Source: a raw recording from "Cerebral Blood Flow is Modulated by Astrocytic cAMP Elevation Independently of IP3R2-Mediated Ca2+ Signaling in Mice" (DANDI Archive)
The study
Astrocytes wrap the brain's blood vessels. The authors ask whether raising astrocyte cAMP changes vessel diameter, and whether this needs calcium release through IP3 receptor type 2 (IP3R2). bPAC, a bacterial enzyme that makes cAMP under blue light, was expressed in mouse cortical astrocytes by AAV.

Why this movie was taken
It is one of many recordings, not chosen for its content, that compare IP3R2 knockout and wild-type mice given blue light. Here: an awake female IP3R2 knockout, 14 weeks, with bPAC in astrocytes; somatosensory cortex from above, one-photon macroscope (560 nm excitation). Left: fluorescence of Pink Flamindo in astrocytes, which brightens as cAMP rises; vessels are dark and single cells are not resolved. Right: smoothed brightness change from the first 18 s (mid-grey none, white +12%, black -12%). Blue light: 18.9 to 19.9 s; the even flash then is light leaking into the camera. The clip is an excerpt (raw frames 231-830 of 1600), 4 raw frames averaged per frame, about 0.8 s apart, 0 to 119.2 s. Bleaching and motion are uncorrected; blood volume, movement and bleaching also alter brightness. Scale not recorded.

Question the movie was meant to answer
Does the astrocyte cAMP signal change after the blue-light pulse in a mouse lacking IP3R2, and if so when, where and in which direction?

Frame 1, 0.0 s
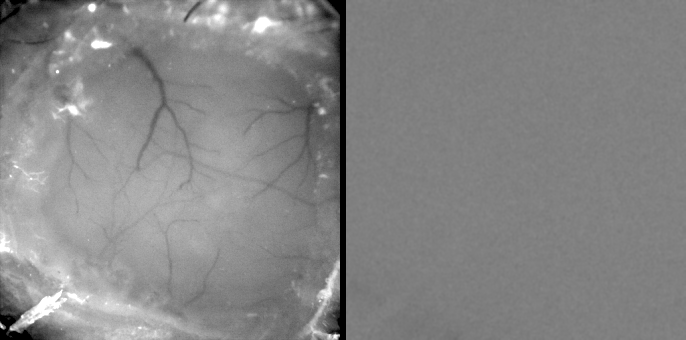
Astrocytes in this cortex tile the tissue and press their endfeet against nearly every vessel, so they can sense neuromodulators and local activity and influence vascular tone. Noradrenaline and other Gs-coupled signals normally drive their adenylyl cyclases to make cAMP, which acts through PKA and Epac until phosphodiesterases break it down. Here bPAC bypasses the receptors: blue light should make cAMP directly inside astrocytes. Gq-coupled signals normally release calcium from the astrocyte's endoplasmic reticulum, largely through IP3R2; this mouse lacks that channel, so any response would have to manage without that route.

The astrocytes are now at rest, before any light. Pink Flamindo gives a diffuse glow across the exposed cortex, the pooled signal of many astrocytes and their fine processes, while branching surface vessels stand out dark because blood carries no sensor and haemoglobin absorbs light. The change map is almost uniformly mid-grey, with no patch or vessel outline, so cAMP signal and blood volume both sit close to their average for the first 18 s. Because that average is the reference, this shows stability rather than an absolute cAMP level. The animal is awake, so spontaneous arousal and vasomotion could still shift the signal before the pulse.

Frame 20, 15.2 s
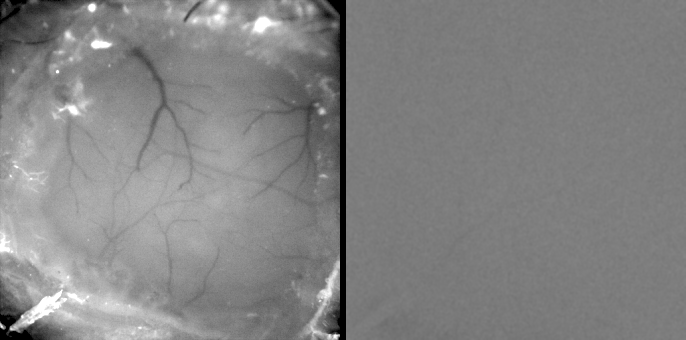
The astrocytes hold their cAMP signal near baseline up to the current frame, with no brightening that persists, as expected before bPAC has been activated.

The vessels are less steady. Around 8 s the whole cortex brightens slightly and the central surface vessel tree shows as a pale outline, and both are gone by 10.4 s. An outline that follows vessel walls and lumens, where there is no sensor, points to blood or movement rather than astrocyte cAMP: briefly narrower vessels would absorb less light, perhaps during a moment of arousal, but a small shift of the awake brain could look the same. A thin oblique vessel in the lower cortex also leaves a faint dark trace at 10.4 s and again now, probably from slow vasomotion as its blood content varies.

These fluctuations are the background a light response must exceed: it should last longer and fill the tissue between vessels.

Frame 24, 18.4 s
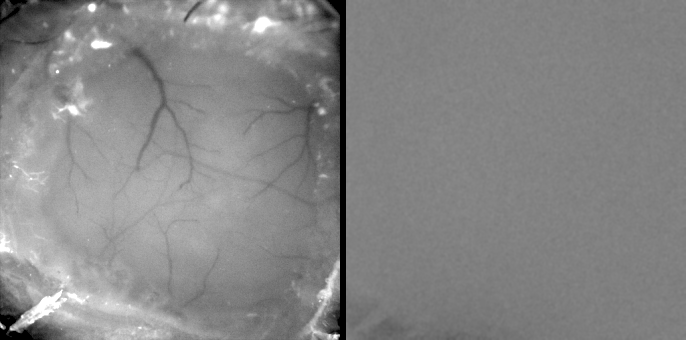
The astrocytes are still at resting cAMP just before the pulse. The tissue between vessels dips very slightly at 16.0 s, is back near baseline by 16.8 s and is marginally brighter now, all within the earlier flicker, so none of it counts as a cAMP response.

The dip comes with a faint dark trace of the central vessel tree, the opposite sign to the pale outline near 8 s. A brief rise in blood volume would absorb more light in both vessels and tissue, so slow vasomotion is a likely cause, though a small brain shift is possible too. By 16.8 s only a thin pale trace remains along one central branch, and it then fades. The lower window margin turns pale at 17.6 s and dark now, probably from movement of the bright edge there.

The astrocytes therefore enter the light pulse with no upward trend that could later be mistaken for bPAC activity.

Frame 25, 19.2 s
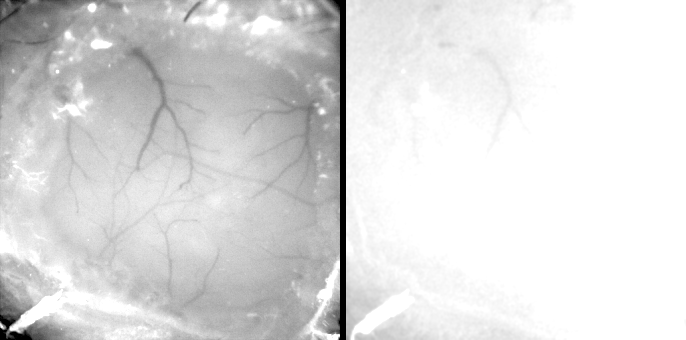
Blue light is now reaching the cortex, so astrocyte bPAC should be switching on: its flavin-binding domain absorbs the light and the attached cyclase starts turning ATP into cAMP, with no receptor or IP3R2 needed. In oocytes bPAC activity decayed in the dark with a time constant of about 10 s after a half-second pulse (PMC8522238), so cAMP can keep building beyond the light here too.

None of that production can be read yet. The cortex jumps by about 11 to 16% within one frame, past the top of the map's range nearly everywhere, and the non-neural margin jumps with it, as leaked light would; Pink Flamindo's own change is hidden beneath it. The leak is uneven, weakest in the cortex farthest from the lateral vessel tree, so the light dose may differ across the tissue. The central vessel tree brightens less than its surroundings, and fine oblique vessels stand out more, probably because haemoglobin absorbs blue light strongly. That contrast is not evidence of dilation, and no vessel visibly changes calibre. The astrocyte response must be judged after 19.9 s.

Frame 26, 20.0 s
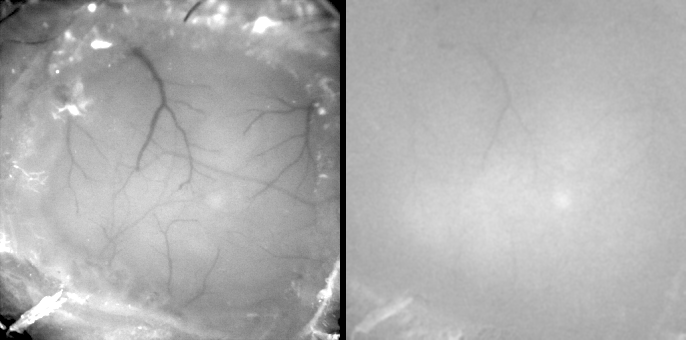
The astrocytes now show the first brightening that could be a bPAC response: cAMP may have begun to rise within about a second of the pulse, which would need only cyclase and ATP, not IP3R2. The flash has dropped away, yet Pink Flamindo remains above baseline across the tissue, most strongly, at about 8%, in a broad central-to-lower patch with a small round focus near 10% inside it. The flash itself was as strong in the lower cortex below the lateral tree as in this patch, yet that region now brightens less. This different pattern suggests signal from the tissue, perhaps where bPAC and sensor expression are highest; the focus did receive the most light. The central vessel tree brightens less, as expected of lumens without sensor, and no calibre change is visible.

This is not yet proof. The non-neural margin is also raised, by nearly 5%, so part of the signal may be leaked light averaged into this frame. Blue light can also brighten some red sensors without cAMP, although Pink Flamindo alone responded little to blue laser light in HeLa cells (PMC5544736). Either should fade soon, whereas continuing cAMP synthesis should sustain or increase the signal.

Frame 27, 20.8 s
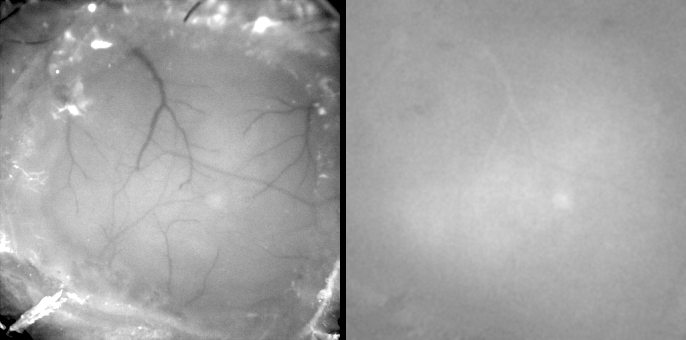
The astrocytes keep most of their brightening now that the light is off, so leaked light no longer explains it: the non-neural lower margin has dropped back to within about 1% of baseline, while the broad central-to-lower patch holds about 7% and its round focus persists. Pink Flamindo is therefore fluorescing more in the tissue itself, consistent with bPAC making cAMP without IP3R2. The patch has not grown, and the whole cortex has dimmed by about 1% as the residual leak cleared, so direct blue-light brightening of the sensor remains possible. Continued growth would favour cAMP; steady decay would favour that artefact.

The central surface vessel tree has switched from dark to a pale outline, while the long oblique vessel running from it toward the lateral tree leaves a faint dark trace, as a lumen without sensor in brightening tissue would. Less blood in the central branches, perhaps from slight constriction, would let more light through, but a similar pale outline appeared near 8 s without light, and a small brain movement is also possible. One frame cannot establish a vascular response.

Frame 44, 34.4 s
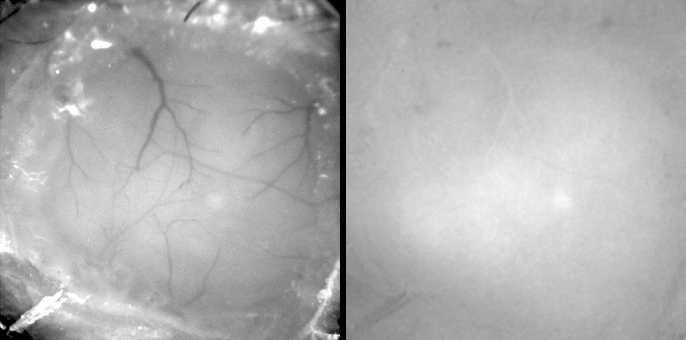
The astrocytes have kept their cAMP signal raised for about 14 s after the pulse, and it has strengthened modestly. After a brief cortex-wide brightening at 21.6 s, the central-to-lower patch climbs from about 7.3% at 22.4 s to 8.4% at 29.6 s, with a smaller gain toward the lateral vessel tree, while the cortex farthest from that tree stays near 3.7%. Most of the response was therefore present within a second of the light, and slow growth added to it. This growth favours continued bPAC synthesis outpacing phosphodiesterase breakdown over a decaying blue-light artefact, and requires no IP3R2, although only a bPAC-free control could exclude slower sensor photoactivation. The round focus stays a steady 1.3 to 1.5 points above the tissue around it, so the growth belongs to the broad tissue.

The central vessel tree loses its pale outline by 22.4 s, is faintly dark to 33.6 s, and is pale again now. When the vessels darken further at 30.4 s the patch dips slightly, as extra blood would cause, yet it persists. The step now lifts all tissue by over 1 point, so it probably reflects movement or reduced blood volume. The central tree's width changes by no more than about 1 to 2%, much of which glowing tissue around it could cause, so no dilation or constriction is resolved.

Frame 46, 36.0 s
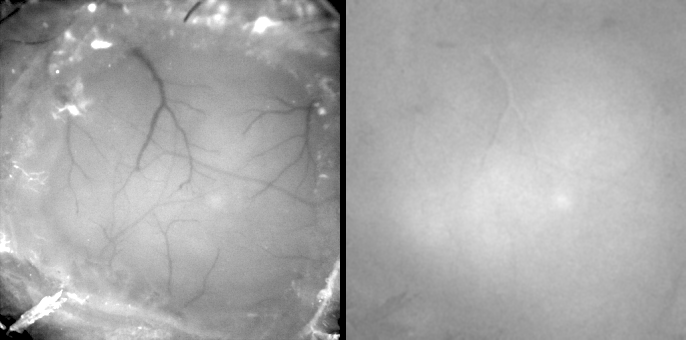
The astrocytes still hold cAMP signal above baseline about 16 s after the pulse, but the extra brightness that appeared at 34.4 s, and held to 35.2 s, is already receding. The patch falls from about 9.5% to 8.1% in one frame, and the cortex beside it, toward the lateral tree and away from it, falls by a similar 1.2 to 1.5 points, while the round focus persists. Phosphodiesterases would probably not clear cAMP so evenly from so much tissue in under 1 s, so this supports blood volume or movement as the source of that late step. The slower rise beneath it remains the better candidate for bPAC-made cAMP.

The central vessel tree is palest at 35.2 s, then thins, with a dark trace along a lower branch. Because tissue dims while the main branches stay pale, a single blood-volume change across surface and deeper vessels does not explain both. A small sideways brain shift accompanies this phase and fits the mixed pale and dark traces, although surface vessels and capillaries could differ. No sustained calibre change is evident.

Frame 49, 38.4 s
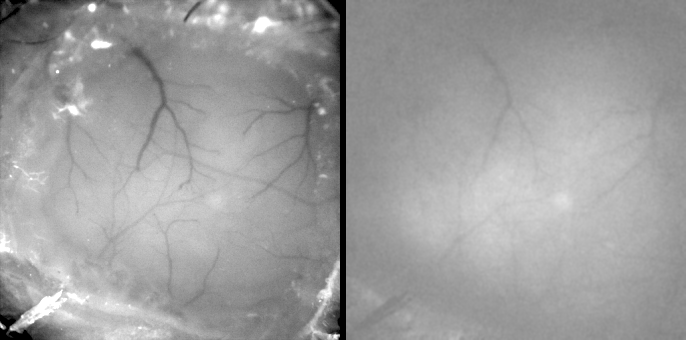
The cortical vessels have probably taken on more blood, partly masking an astrocyte cAMP signal that is still raised. The thin oblique vessel below the central tree darkens first, clearly by 37.6 s, while the central tree goes from pale to mixed to dark, and the lateral tree darkens by 38.4 s. Because vessels running in different directions darken without matching pale edges, added haemoglobin fits this phase better than the brain shift favoured at 36.0 s. The lower margin does show paired pale and dark traces, so some movement remains likely.

The oblique vessel may be an arteriole that dilates ahead of the others, though vessel type is not identified and no calibre change is resolved. Similar dark traces appeared before the pulse, so vasomotion or arousal could explain this without cAMP.

Tissue dims too, most on the side away from the lateral tree, as extra capillary blood would cause. The central-to-lower patch and its round focus persist, so astrocyte cAMP has probably not collapsed.

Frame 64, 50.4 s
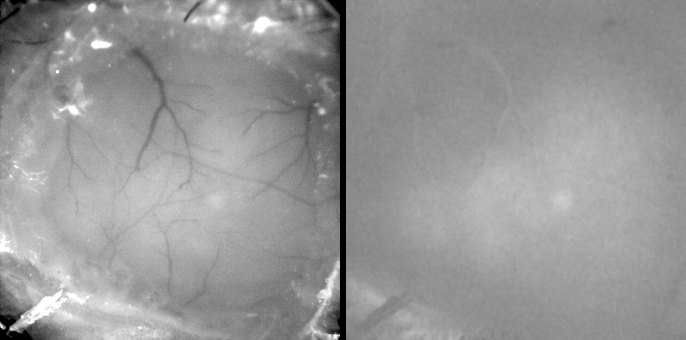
The astrocytes' cAMP signal is now declining, with phosphodiesterase breakdown probably outpacing bPAC, which should be shutting off. By 40.0 s the dark vessel traces have gone and the central-to-lower patch recovers from 6.5% to 7.4%, supporting the earlier view that extra blood was masking it, but it stays below the roughly 8% held before 34 s. It then fades to about 5.2% by 47.2 s and 4.5% now, about 30 s after the pulse. The round focus keeps its excess of about 1.3 points over its surroundings, so it stands out more only because they have dimmed.

The vessels interrupt this decline. At 48.0 and 48.8 s the central tree turns its palest so far and the whole cortex brightens by up to 2 points, carrying the patch to 7.2%; the surge collapses by 49.6 s. Renewed cAMP would be unlikely to rise and vanish this fast across all tissue. A slight sideways brain shift at 47.2 s comes first, so a body movement or arousal probably started it. In other awake mice, large draining veins lose haemoglobin briefly when running begins (PMC11931294); the central tree could be doing something similar, although neither vessel type nor behaviour is recorded here. No lasting calibre change is resolved.

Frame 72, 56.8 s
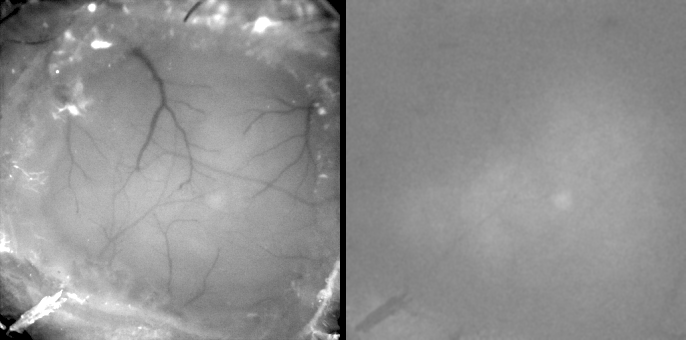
The astrocytes' cAMP signal is still falling about 37 s after the pulse, consistent with phosphodiesterases outpacing residual bPAC, but the central-to-lower patch has not returned to baseline. It stands at 3.9% at 52.8 s, when the vessels darken, and is weaker, at 3.5%, by 56.0 s, even though the central tree is pale then, so added blood does not easily explain the overall decline. The last dimming, to 2.9% at 56.8 s, also reaches the surrounding tissue, so it probably includes blood volume or movement. The round focus falls in step with the tissue around it and keeps an excess of about 1.4 points.

The vessels alternate quickly: the central tree is pale to 51.2 s, dark with the lateral tree at 52.8 s, and pale again by 55.2 s. The thin oblique vessel below it darkens one frame earlier, at 52.0 s, as it did near 38 s, and is again the only one faintly dark now. An arteriole filling ahead of the others would do this, whereas a change of focus should touch all the vessels together. No sustained calibre change is evident.

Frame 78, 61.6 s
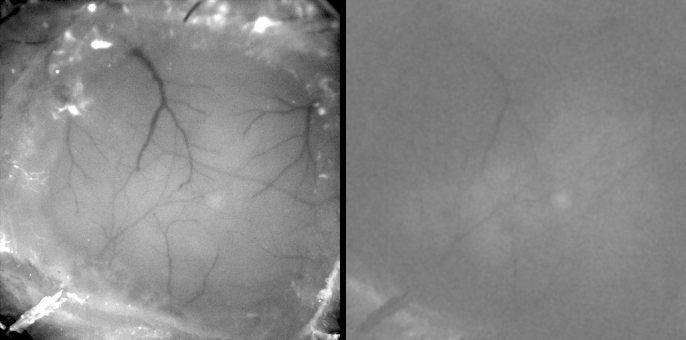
The astrocytes still hold a weak cAMP signal about 42 s after the pulse, and a probable rise in blood volume is now partly hiding it. The central-to-lower patch stays roughly level to 60.8 s, then dims by 61.6 s together with the tissue around it. That step is too abrupt and widespread to be phosphodiesterase clearance alone, and the round focus persists through it.

The vessels repeat the order seen around 38 s. The oblique vessel darkens first, by 60.8 s, while the central tree is still pale; the central tree then turns dark within one frame, along with the lower vertical vessel and, faintly, lateral branches. This recurring lead is what an arteriole filling or dilating ahead of other vessels could produce, and makes a focus shift alone less convincing. The lower margin has been pale since 58.4 s, however, so movement still contributes. No calibre change is resolved, and similar pre-pulse fluctuations favour vasomotion or arousal over a cAMP-driven response.

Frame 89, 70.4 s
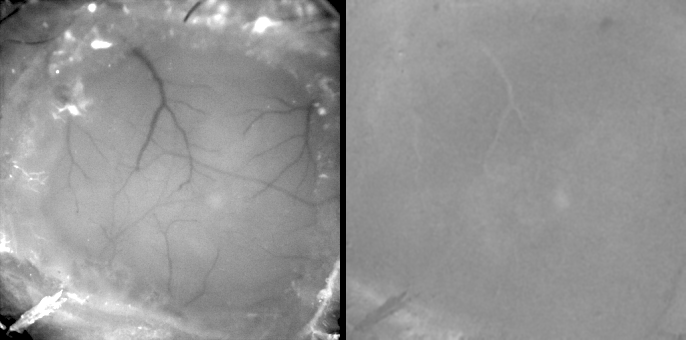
The astrocytes probably still hold a small, declining cAMP signal about 50 s after the pulse. The clearest view comes at 64.8 to 65.6 s, when vessel traces are nearly absent: the central-to-lower patch, at 1.1 to 1.3%, is weaker than at 63.2 s but still brighter than the cortex farthest from the lateral tree, which is back at baseline. That is consistent with phosphodiesterases clearing the remaining cAMP.

The late brightening is a different process. The central tree is dark at 68.0 s, still thinly dark at 68.8 s, then pale by 70.4 s together with a smaller neighbouring vessel, while the whole cortex brightens. Less blood would lighten vessels and tissue alike, perhaps during arousal. A slight sideways brain shift at 69.6 s comes just before the pale phase, so movement contributes, and no calibre change is resolved.

The patch now almost merges with its surroundings because the cortex away from the lateral tree rises by nearly 3 points from 68.0 s, against about 1 point in the patch. This lost contrast therefore says little about cAMP. The round focus remains, though its excess has slipped to about 1 point.

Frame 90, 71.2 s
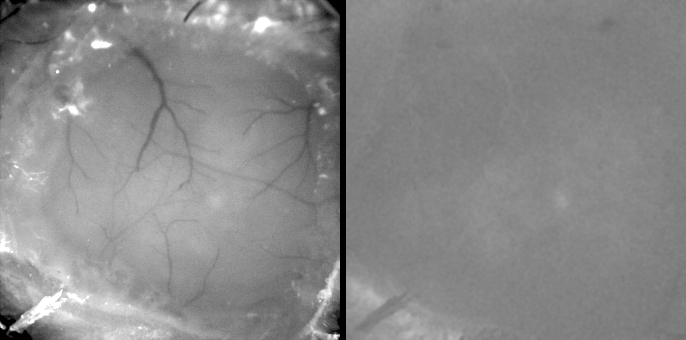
The brightening that spread across the cortex at 70.4 s reverses within one frame, and the astrocytes' small remaining cAMP signal shows through again about 51 s after the pulse. The tissue dims most around the central tree and on the side away from the lateral tree, while that tree and its smaller neighbour lose most of their pale outlines. Vessels and tissue returning together fits blood refilling after a brief loss, perhaps at the end of a short arousal, though the brain settling after a movement could look similar. Phosphodiesterases would be unlikely to clear cAMP so abruptly.

The central-to-lower patch is again faintly brighter than its surroundings, and the round focus persists. This supports the 70.4 s reading that the patch had been merged into brightened tissue rather than lost. It remains weak, so residual cAMP is probable but not certain, and no calibre change is resolved.

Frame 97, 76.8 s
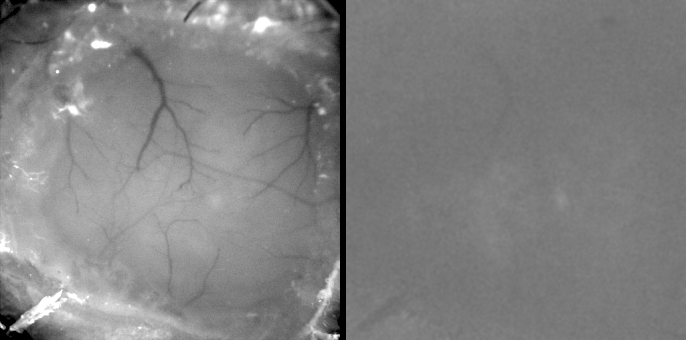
The astrocytes still seem to hold a small cAMP signal about 57 s after the pulse, while a slower, tissue-wide dimming develops around it. From 72.8 to 75.2 s most of the cortex slips to just below its pre-pulse level, yet the central-to-lower patch and round focus stay faintly brighter than their surroundings. A drop this widespread is unlikely to be phosphodiesterase clearance alone. Extra capillary blood is plausible, and accumulated bleaching may lower the whole level, so the dim tissue does not show cAMP below rest.

The oblique vessel darkens briefly at 76.0 s, then the central tree turns faintly dark by 76.8 s as the oblique trace fades. This is the order seen near 38 and 61 s, but weaker, and fits recurring vasomotion or arousal better than a single cAMP-driven response. The tissue dimmed before either vessel trace appeared, so blood in these surface vessels cannot explain it all. The lower margin flickers too, so some movement remains; no calibre change is resolved.

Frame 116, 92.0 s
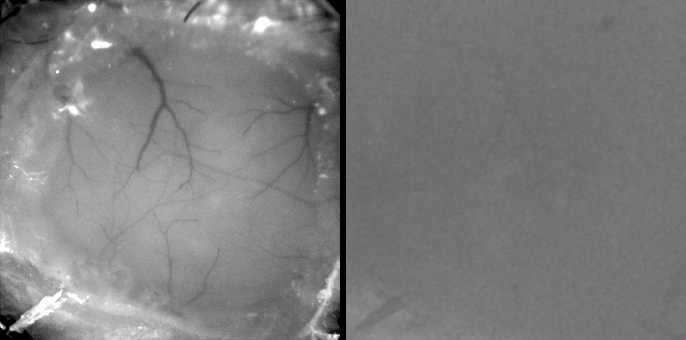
The astrocytes appear to have cleared nearly all the light-evoked cAMP by about 72 s after the pulse, as expected if bPAC has shut off and phosphodiesterases have removed what it made. The central-to-lower patch and round focus remain visible to about 84.8 s, weaken by 87.2 s and are barely distinguishable now. The focus loses its excess gradually, from about 0.7 to 0.2 points, after outlasting every earlier blood or movement fluctuation. Such a smooth loss points to fading tissue signal, although decaying sensor photoactivation could look similar.

The vessels keep flickering meanwhile. The central tree is faintly dark at 80.0 s, more clearly at 82.4 s and again at 85.6 s, and faintly pale at 80.8 and 88.8 s; the whole cortex moves with it, between its pre-pulse level and about 1% below. The patch and focus weaken through both phases, so surface blood volume is a poor explanation for their loss. Bleaching cannot produce the brief recoveries but may contribute to the lasting drop, with capillary blood adding the fluctuation. The lower margin still flickers, so some movement remains, and no calibre change is resolved.

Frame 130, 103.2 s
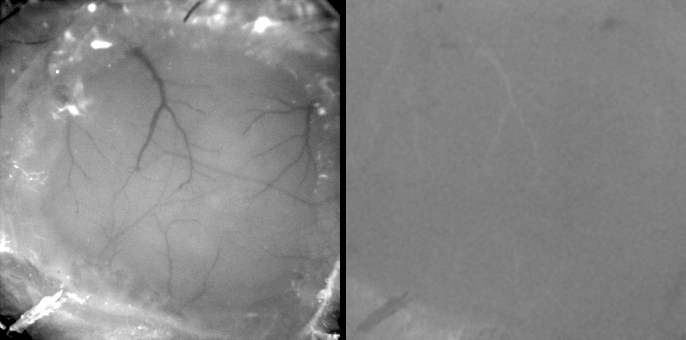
The astrocytes settle to resting cAMP from about 72 to 83 s after the pulse. A last faint trace of the patch and round focus is still present near 94.4 s, and the focus loses the rest of its excess by about 97 s. Neither re-forms afterwards, so there is no sign of a second round of synthesis or a delayed wave, which fits bPAC being off and its cAMP cleared.

The vessels supply the remaining activity. The cortex brightens by about 1 point with a pale central tree at 93.6 s, sinks to about 1.6% below its pre-pulse level at 95.2 s and stays roughly 0.6 to 1.4% below it to 101.6 s. It brightens again from 102.4 s as the tree and a smaller neighbour turn pale. Brief blood loss, perhaps during arousal, would lighten vessels and tissue together, as near 8 and 70 s. The lower margin is dark in the first episode but pale in the second, so one repeated brain shift is a weaker explanation, though movement contributes.

This rebound brings the tissue back to its pre-pulse level, so bleaching alone cannot explain the earlier deficit. No calibre change is resolved.

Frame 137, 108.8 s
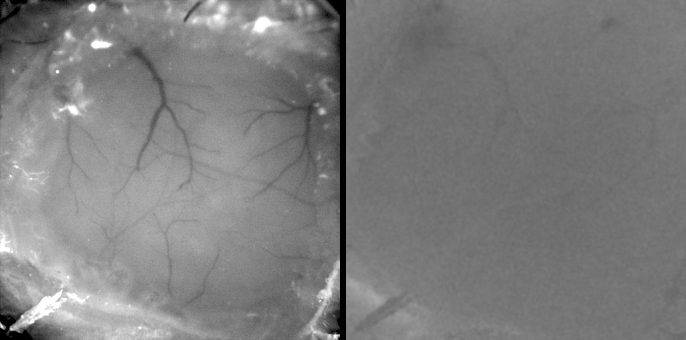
The vessels appear to lose some blood and then refill within about 5 s, while the astrocytes stay near resting cAMP about 89 s after the pulse. The central tree, pale since before this interval, and its smaller neighbour are palest from 104.8 to 105.6 s, when the cortex brightens most on the side away from the lateral tree. The tissue dims again from 106.4 s, the pale outlines have largely gone by 108.0 s, and the cortex sinks about 1.3% below its pre-pulse level as the central and lateral trees turn faintly dark at 108.8 s.

The oblique vessel leads the refilling: it is clearly dark at 108.0 s, one frame before the central and lateral trees. That fits an arteriole leading other vessels during vasomotion or arousal. Its pale trace at 104.0 s is harder to read, because the central tree is already pale and the tissue dips by almost 1 point in that single frame. A slight sideways brain shift and a dark edge beside the central tree show that movement contributes then. No calibre change is resolved.

The brightening avoids the former central-to-lower patch, and neither patch nor round focus re-forms, so it is unlikely to be renewed bPAC-driven cAMP synthesis.

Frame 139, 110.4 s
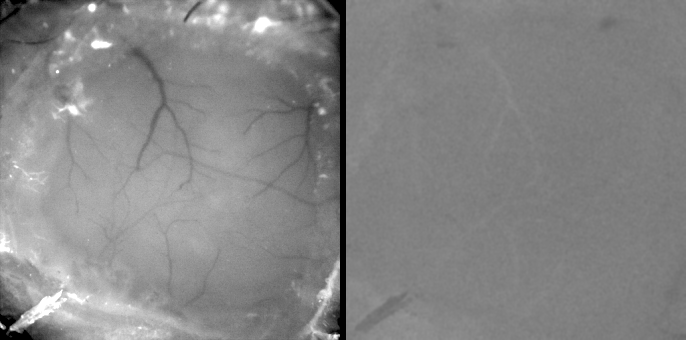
The vessels appear to give up the blood they had just gained, while the astrocytes stay near resting cAMP about 90 s after the pulse. The central tree switches from faintly dark to pale by 109.6 s and stays pale now, joined by the oblique vessel and, weakly, the lower vertical vessel. The tissue between them climbs from below its pre-pulse level almost back to it over the same 1.6 s. Less haemoglobin would lighten vessels and tissue together, and bleaching cannot reverse, so the dip at 108.8 s was mostly blood or movement rather than cAMP falling below rest.

The oblique vessel may already be faintly pale at 108.8 s, before the central tree switches, which weakly supports its lead. The lower margin loses its pale signal as the cortex brightens, so movement contributes too.

The recovery is nearly even, without the former central-to-lower patch or round focus, so it does not look like renewed bPAC-driven synthesis. No calibre change is resolved.

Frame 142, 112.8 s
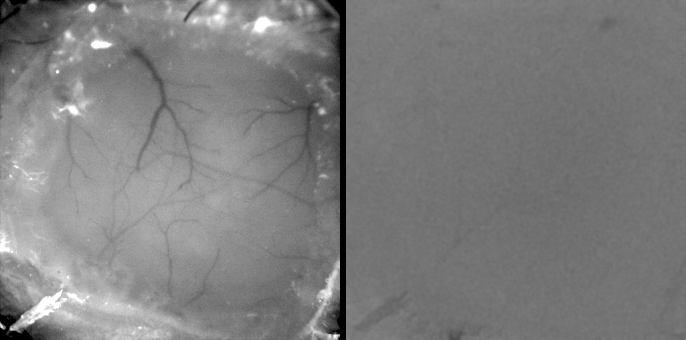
The vessels appear to be entering another filling phase, while the astrocytes stay near resting cAMP about 93 s after the pulse. The pale outlines of the central tree and oblique vessel vanish by 111.2 s as the whole cortex dims, and the tissue then sinks a little further below its pre-pulse level. Only at 112.8 s does the oblique vessel, with a fine branch joining it, turn faintly dark, while the central tree remains unmarked.

That repeats the oblique vessel's early darkening, as an arteriole filling ahead of the others might produce. Its fine branches also look crisper now, though, so a small change in focus could contribute, and the lower margin darkens from 111.2 s, which points to some movement.

Because the dimming is broad and most of it comes within one frame, blood or movement explains it better than phosphodiesterase activity. Neither patch nor round focus returns, and no calibre change is resolved.

